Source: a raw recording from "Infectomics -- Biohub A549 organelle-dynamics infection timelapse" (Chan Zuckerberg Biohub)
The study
Live A549 human lung adenocarcinoma cells carrying fluorescent reporters were imaged in 3D over time on Mantis, a correlative label-free and light-sheet fluorescence microscope, under three conditions: uninfected, Zika virus (MOI 5) and dengue virus (MOI 5). With this marker, 81 fields were filmed per condition.

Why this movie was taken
It is one field of the Zika well (B4), recorded as part of a systematic collection on organelle dynamics during infection; nobody chose it for what it shows, and it may be uneventful. Left panel: fluorescence, green = CAAX-mScarlet (plasma membrane), magenta = H2B-IFP (nucleus). Right panel: label-free phase of the same field, one plane. There are 11 frames, 120 min apart, from 5 h to 25 h after infection (taking the archive's 'hours post perturbation' as the first frame); 0.260 µm per pixel. No channel reports which cells are infected. Fluorescence is a projection that may not span the cells' whole depth, shown with gamma 0.7 and fixed contrast; the brightest parts can saturate. Bleaching, drift and focus were not corrected. Fields of one well can overlap, so they are not independent replicates. At 2 h intervals, short events can be missed.

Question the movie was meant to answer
What, if anything, changes in the cells' shape, plasma membrane, nuclei, number and phase appearance between 5 h and 25 h after Zika virus was added?

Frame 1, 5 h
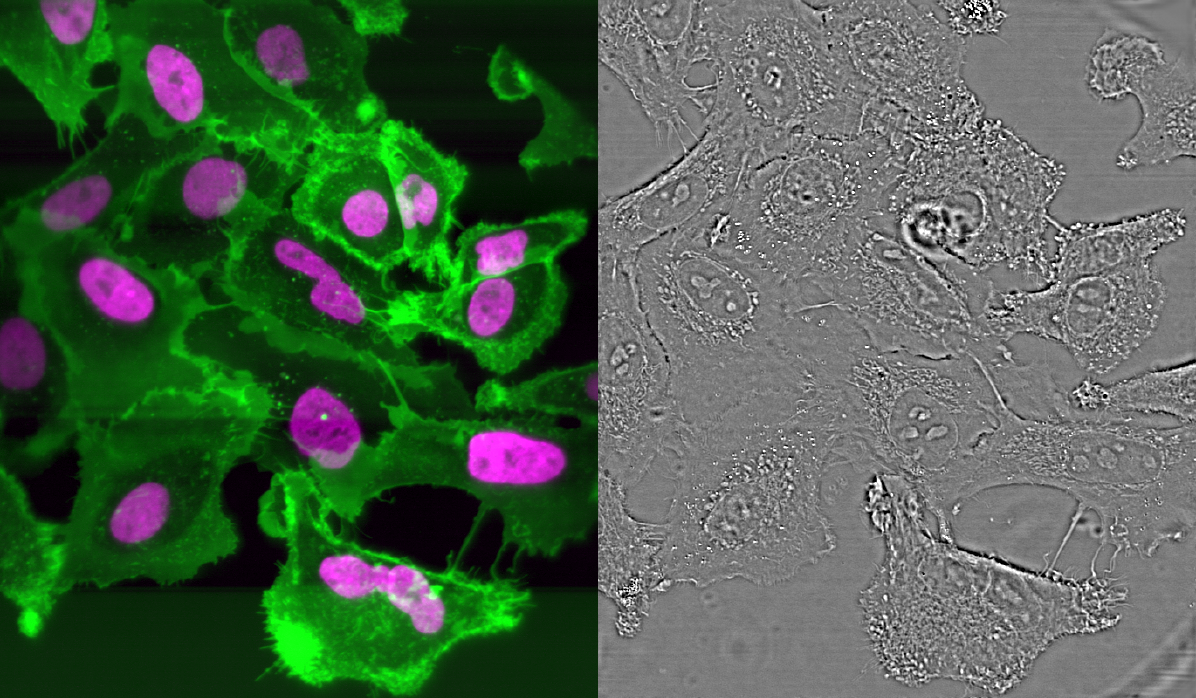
A549 cells, a lung adenocarcinoma line, form a loose, still-gapped epithelial sheet here. CAAX-mScarlet is anchored by its lipid tail in the inner leaflet of the plasma membrane, so it outlines ruffles, filopodia and overlapping lamellae. The fine intracellular puncta are probably endosomes carrying membrane inward. H2B-IFP marks chromatin. Zika virus is known to enter by endocytosis and replicate on remodelled ER membranes near the nucleus; neither marker reports ER or virus, so any effect must show indirectly, as rounding, vacuoles, detachment, altered nuclei or stalled proliferation.

At 5 h, when viral RNA synthesis should only be starting, most cells look well attached and metabolically ordinary. They are flat, with spiky edges and thin strands, probably retraction fibres or adhesive tethers, bridging a gap. Most nuclei are smooth ovals, with nucleoli excluding H2B and standing out in phase, and perinuclear granules suggest lipid droplets or other vesicles. No condensed mitotic chromosomes are evident.

One large cell carries a chain of nuclear lobes and another a two-part nucleus, probably from earlier faulty division in this aneuploid line; their presence this early argues against blaming Zika. A dense, vacuole-like body in the cluster may be an engulfed or overlying dying cell. This is the baseline.

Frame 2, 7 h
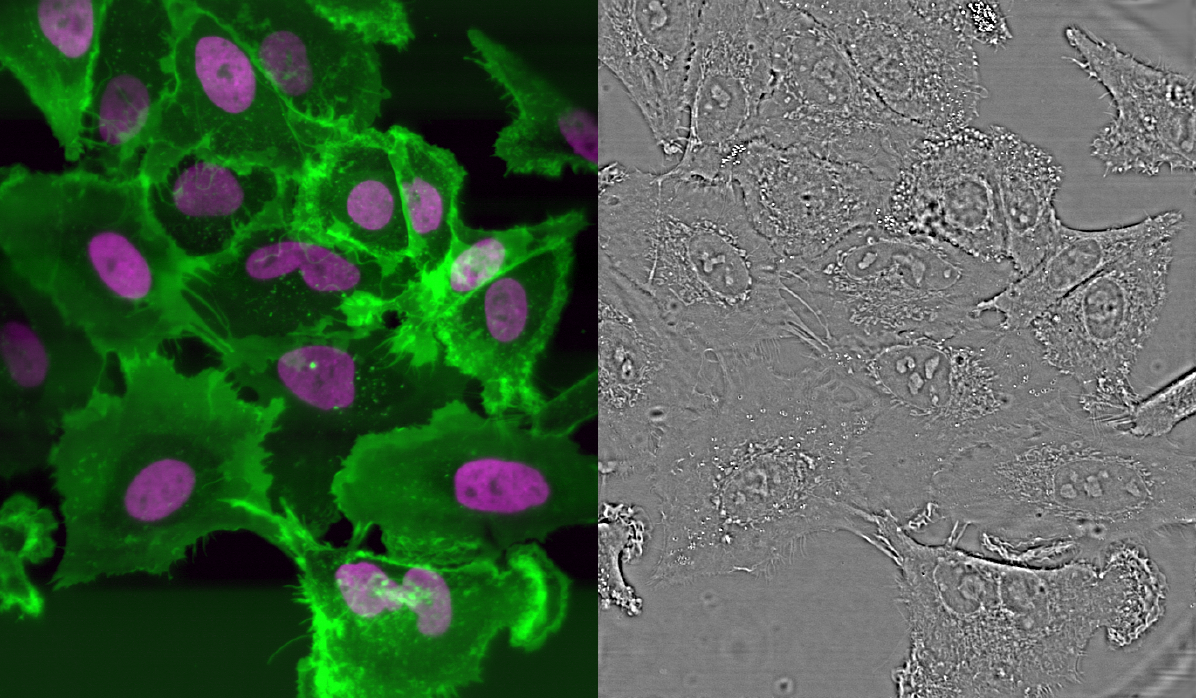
The sheet is remodelling by crawling, with no visible cytopathic effect yet. The cells beside the gap spread broad, spiky-edged lamellae, probably driven by branched actin, into the space once crossed by thin strands, nearly closing it. The lower-left cell, separated from the multilobed one at 5 h, has reached across and now joins it by a bundle of tethers. Nuclei travel with their cells, and one upper-left cell has migrated about 28 µm up beside its neighbours. I see no rounding or mitosis, and new cell material at the upper right suggests migration into view.

The multilobed cell now shows two main nuclear masses with CAAX-rich membrane concentrated between them, probably a recycling or Golgi compartment, or overlying folds, while its edge curls into a ruffle. Chromatin was deformed rather than fragmented. The dense body has mostly broken down, leaving small dark granules against the nucleus of the same round-nucleus cell: part may have detached or been digested.

H2B-IFP dims across nearly all nuclei, more consistent with bleaching than a chromatin response, since uninfected fields also dim most between 5 and 9 h. Early infection remains possible but undetectable with these markers.

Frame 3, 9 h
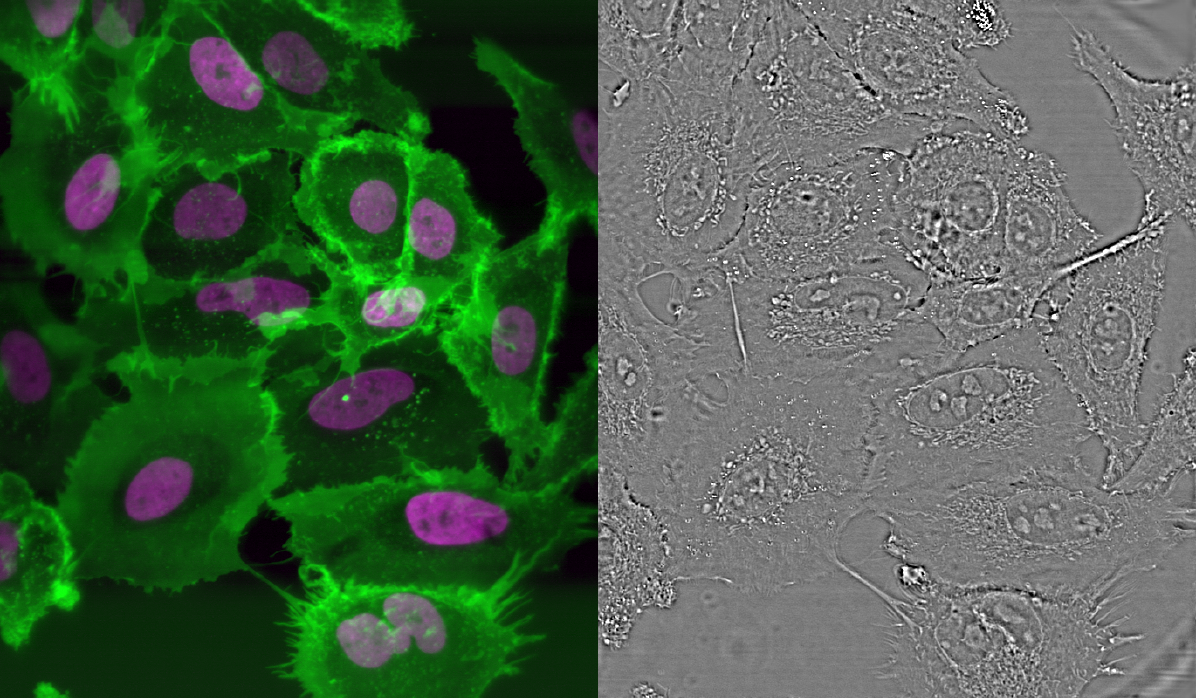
The sheet is still remodelling by migration, and cells are now pulling apart as well as spreading. The two cells side by side at the right margin have separated: the smaller crawled inward, leaving a long straight process in phase, probably a trailing tail still held by adhesions, while its neighbour spread taller. The upper-left cells crawled upward, and cells entering from the right and lower left put more membrane into view.

The multilobed cell has pulled in its broad lamella, leaving spiky retraction fibres and one thinned tether, and a hole reopens beside it. Its nuclear lobes lie closer together and the bright CAAX focus between them is gone, favouring a transient fold or compartment over a fixed structure. The central nucleus has elongated, probably strained by its spreading cell.

Retraction in one already abnormal cell, still attached, is weak evidence for a Zika effect. Nucleoli remain distinct, and I see no mitosis, condensed chromatin or widespread vacuolation.

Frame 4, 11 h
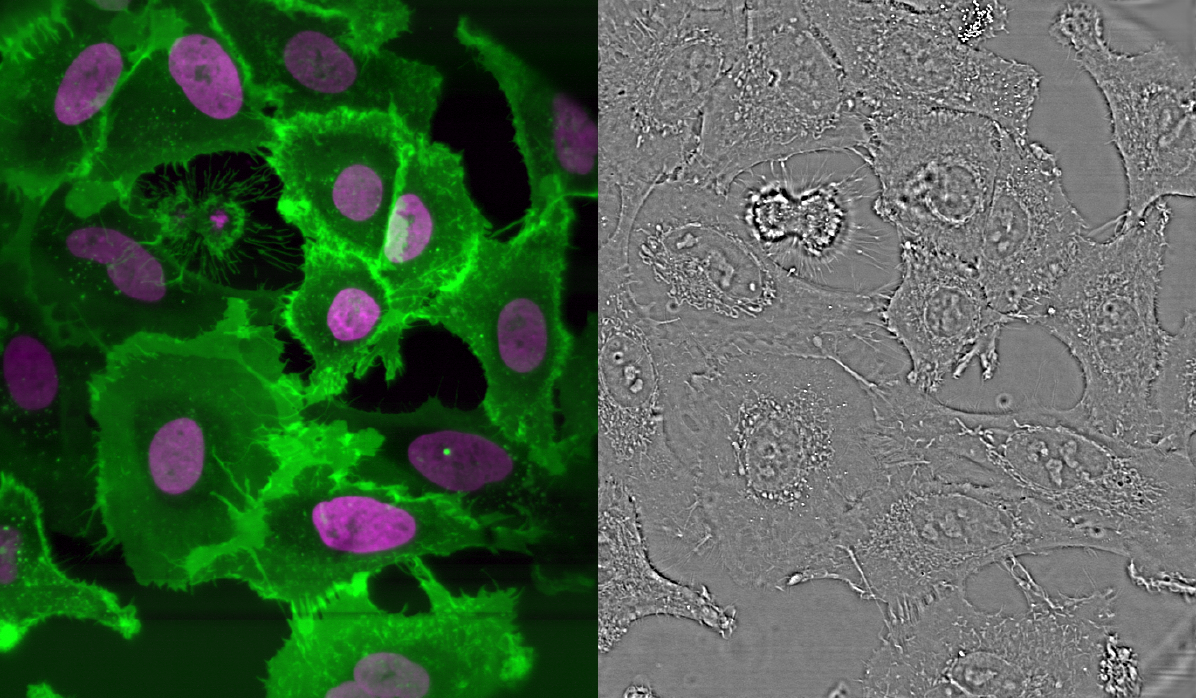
One cell has entered mitosis and appears to be dividing, the first division in this field. The flat cell with an oval interphase nucleus in the upper-left cluster has rounded up. It is now two similar, phase-dense lobes joined at a waist, as expected when an actomyosin ring constricts in cytokinesis. CAAX-labelled retraction fibres radiate across the space it vacated, probably keeping its hold on the substrate. H2B shows two small masses, one bright and one faint, one in each lobe, as expected of segregated chromatids; their unequal brightness perhaps means much of the raised cell lies outside the projection. Apoptosis could also condense and scatter chromatin, but one mass per lobe, the symmetric waist and the intact fibres favour division. At least this cell, of unknown infection status, was not blocked from entering mitosis.

Elsewhere migration continues. The central cell moves about 30 µm away from the small cell above it, carrying its nucleus and persistent CAAX spot, and opens a hole with a smooth, concave edge. The long phase-bright process at the right is gone, consistent with a tail that retracted. The multilobed cell has moved down and is less spiky, weakening the case that its retraction was cytopathic.

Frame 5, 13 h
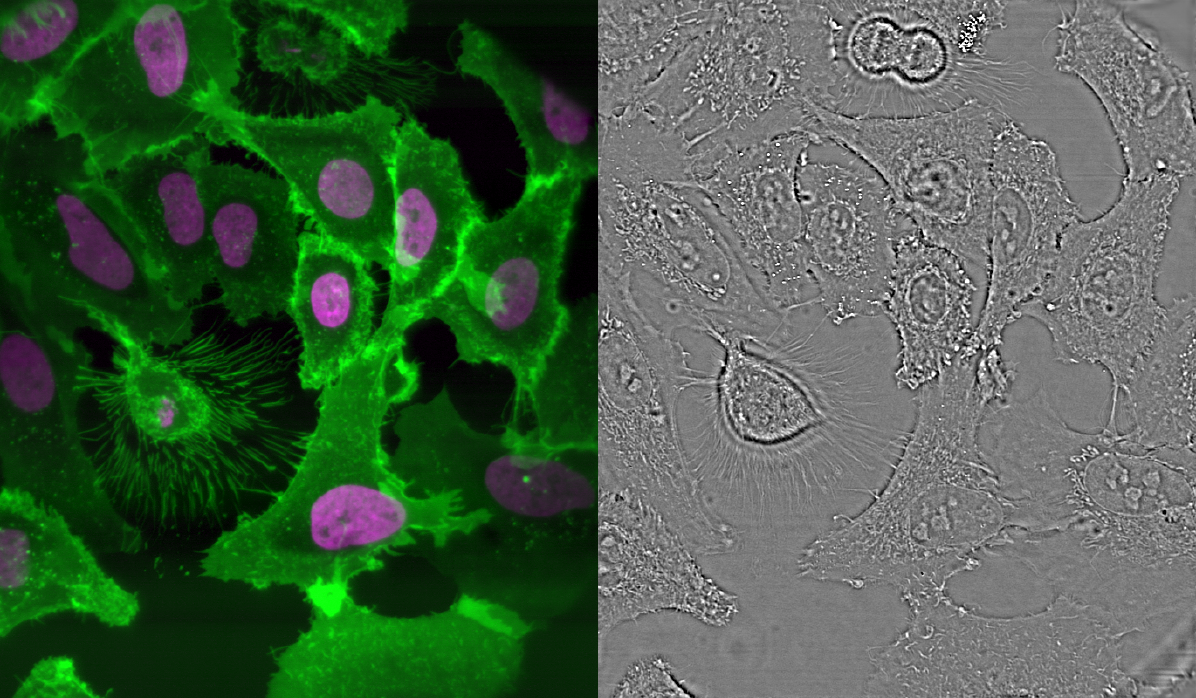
The first mitotic cell has got through chromosome segregation: where the two-lobed cell stood, two nuclei with re-formed nucleoli now lie side by side in flattened halves. This makes division, not apoptosis, the explanation for the rounding. The cleft between the halves is clear only at their ends, however, and no bright CAAX border runs between the nuclei, so final separation is not shown.

Two more cells have rounded up. The broad cell left of centre has drawn in its whole lamella, leaving a dense halo of CAAX-lined retraction fibres that mark its former footprint. Its oval nucleus has become a small, irregular H2B clump, so it is probably in early mitosis, with cortical actomyosin contraction and osmotic pressure lifting the body. Its teardrop outline suggests one strong adhesion still holds. Early death is possible, but I see no blebs. The upper cell is pinched into two smooth lobes, as in cytokinesis, with a faint H2B mass in each; most of its chromatin probably lies above the projection.

The large-nucleus cell below has extended a lamella upward into the vacated space. With cells of unknown infection status still dividing, there is no clear Zika effect.

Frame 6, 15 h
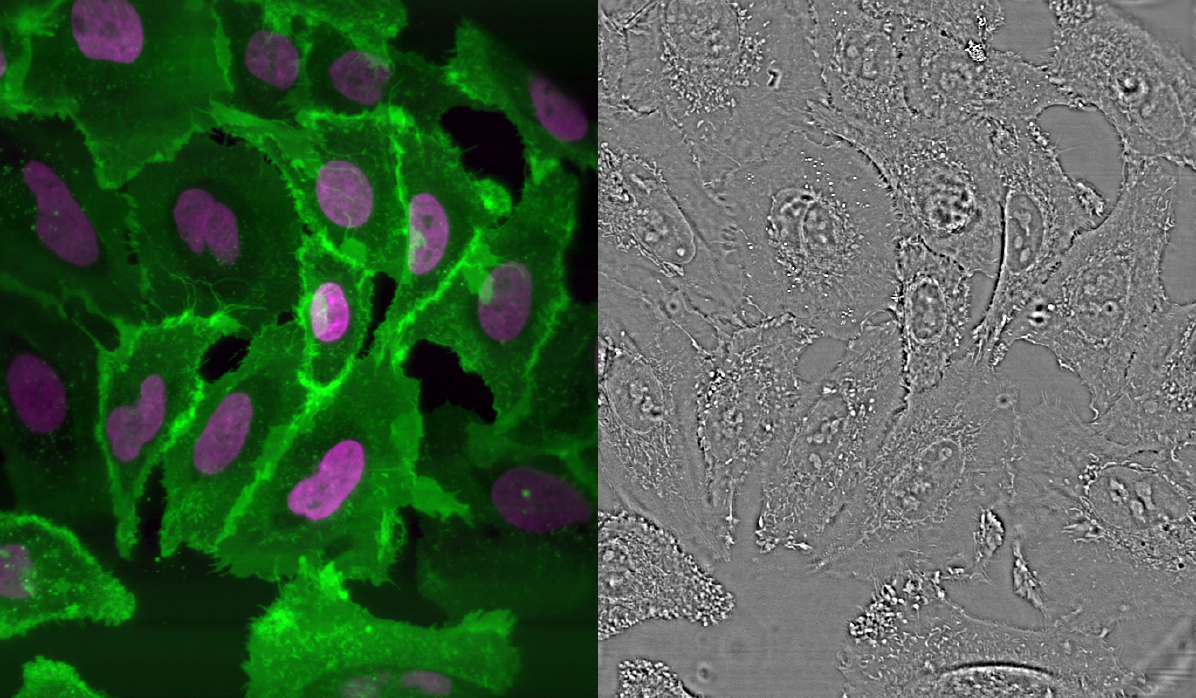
The cell that rounded up left of centre has completed mitosis and respread: two cells, one with an oval nucleus and one with a kidney-shaped nucleus, now fill its retraction-fibre footprint, with a CAAX-bright border between them. Daughters commonly respread along such fibres, which mark retained adhesions. The pinched upper cell has also resolved into two flat cells with interphase nuclei, so both roundings were division, not death.

The first division has probably failed at its last step. Its two separate nuclei now touch or overlap inside what looks like one broad cell, with granules encircling the pair. The daughters have probably merged after incomplete abscission, although one may overlie the other. Such failure also occurs in uninfected aneuploid lines.

The large-nucleus cell spreads and its nucleus becomes bean-shaped, probably under cytoskeletal strain. Dark vesicle-like spots lie over the round nucleus of the cell that has carried the dense body and then its granules since 5 h. They are therefore more probably old debris, engulfed or riding on top, than newly formed viral vacuoles. Proliferation continues, and no cell is visibly dying.

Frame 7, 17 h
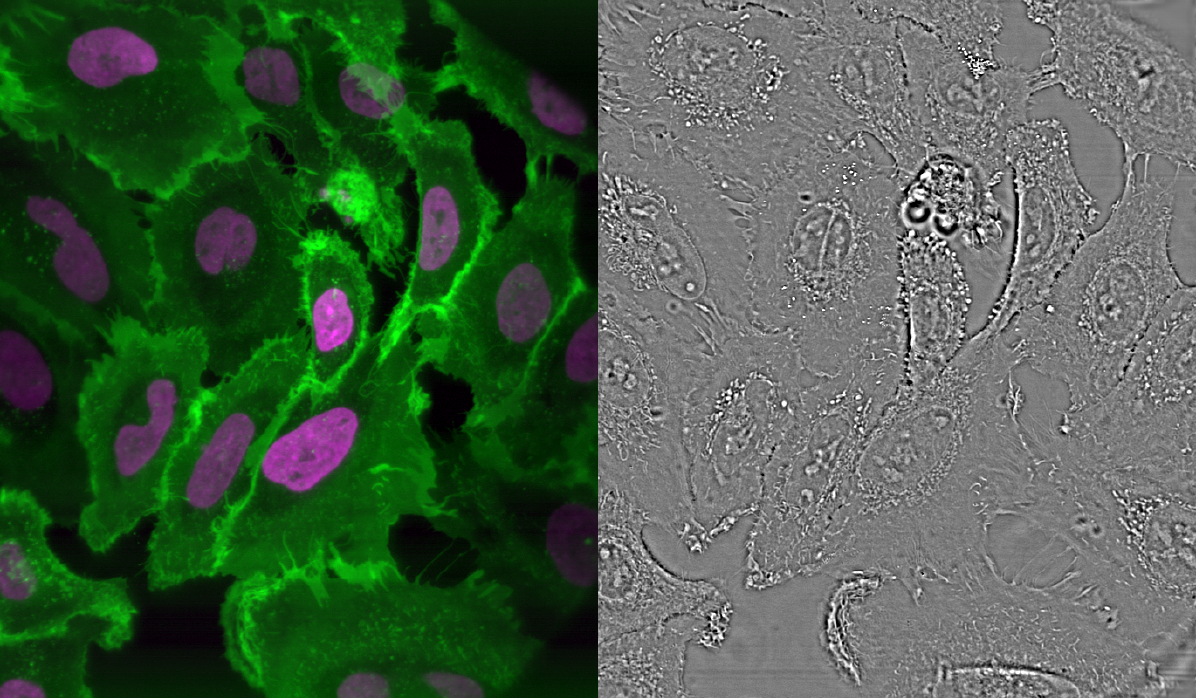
The central cell that has carried dark granules since the first frame has collapsed, probably by apoptosis and the first clear death in this field. Its flat body has drawn into a granular, phase-dense mass with large round vacuoles or blebs, and CAAX-labelled membrane is crumpled into a bright clump. Its oval nucleus has been replaced by a few small, separate H2B fragments at one side of the mass, as in karyorrhexis. Mitotic cells here instead had smooth outlines and retraction-fibre halos, which this ragged, bubbly body lacks.

Zika is known to cause vacuolation in other human cells (PMC7508361) and can also trigger apoptosis. But the granules over this cell are as old as the movie, so they are poor evidence for viral vacuolation. They could mark a cell already stressed or one that had taken up debris, and one death of unknown infection status could be ordinary turnover.

Neighbours remain spread and continue migrating. The large-nucleus cell extends toward the gaps beside it, and its nucleus broadens from bean to oval, probably as strain relaxes or it flattens. The kidney-shaped daughter nucleus bends further without fragmenting. The paired nuclei still touch within one broad cell, supporting failed abscission.

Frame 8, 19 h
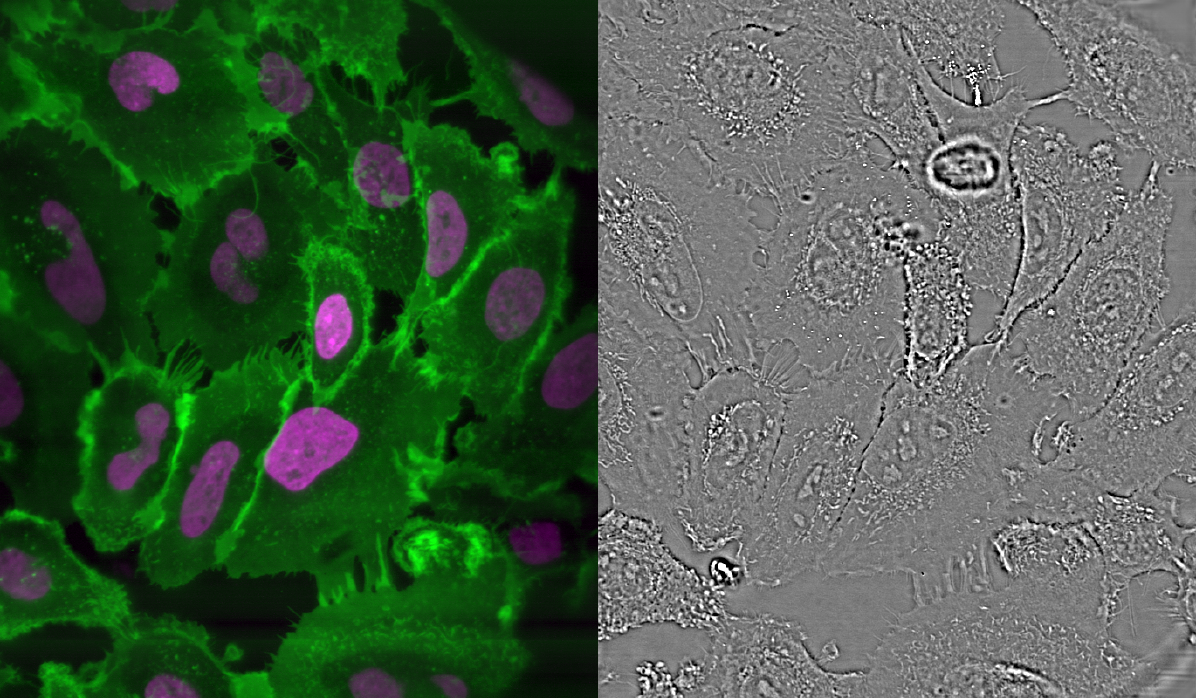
The dead central cell has broken up, and its neighbour is filling the vacancy. Scattered dark granules now lie beside the paired-nuclei cell, and a compact, smooth phase-dense body, probably the main remnant, overlaps a nucleus near where the mass stood. That nucleus most likely belongs to the cell just above, which crawled down about 22 µm, trailing a smooth, concave rear. The remnant may be engulfed or simply lie on top. With the dead cell's chromatin already in fragments, respreading is very unlikely.

Several living cells now have more indented nuclei. The upper-left oval has gained a deep notch, the paired nuclei look more lobed, and the kidney-shaped daughter nucleus is more pinched. Zika gathers actin, microtubules and vimentin into a cage around the nucleus in other human cells (PMC10766649), which might press on it. But uninfected fields of this experiment hold kidney-shaped and lobed nuclei from 5 h onward, and actomyosin alone distorts nuclei in cancer lines (PMC5527285), so the bends are not evidence of infection.

The large-nucleus cell spreads toward the multilobed cell, meeting it through finger-like protrusions, while the lower-right cell enters the remaining gap behind a thick CAAX-rich ruffle.

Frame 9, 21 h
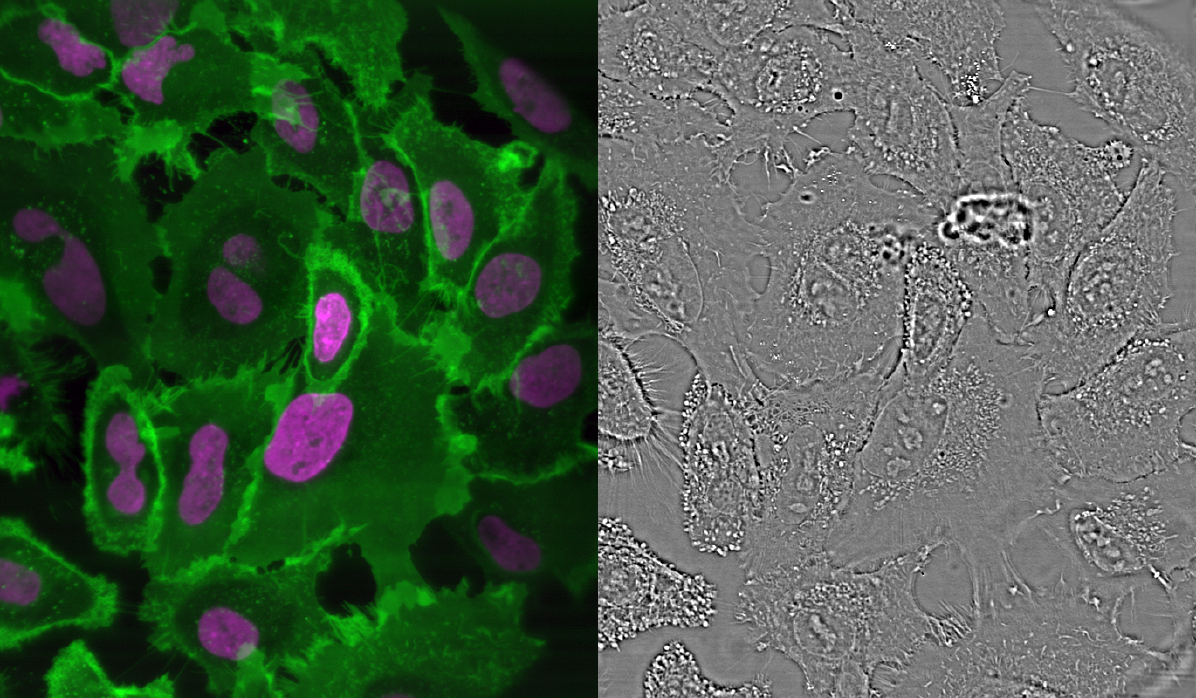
More nuclei are now constricted, while the sheet goes on closing its gaps. The kidney-shaped daughter nucleus has become two lobes joined by a narrow neck, its sister has gained a waist, and the left-hand nucleus has pinched off most of one lobe. In the upper left, the notched nucleus has become irregular, and a second cell with a lobed nucleus now lies against it across a CAAX border. It may have crawled in, or the pair may be daughters of a division between frames. The kidney-nucleus cell has also narrowed, with a CAAX-rich rim and crowded peripheral vesicles. Squeezing by contractile actomyosin could explain the bending; pressure from Zika compartments is only a guess, as uninfected cells here show such shapes too. The paired nuclei have moved apart into a larger oval and a small round one, supporting a binucleate cell.

The dead cell's remnant has turned from smooth to ragged and bubbly, so it is probably still breaking up.

The lower cell crawls up to meet the large-nucleus cell, leaving smooth-edged holes. At the left margin a cell has drawn in behind radiating fibres, with smaller, brighter, jagged-edged H2B, as of condensed chromosomes: probably early mitosis, though death is not excluded.

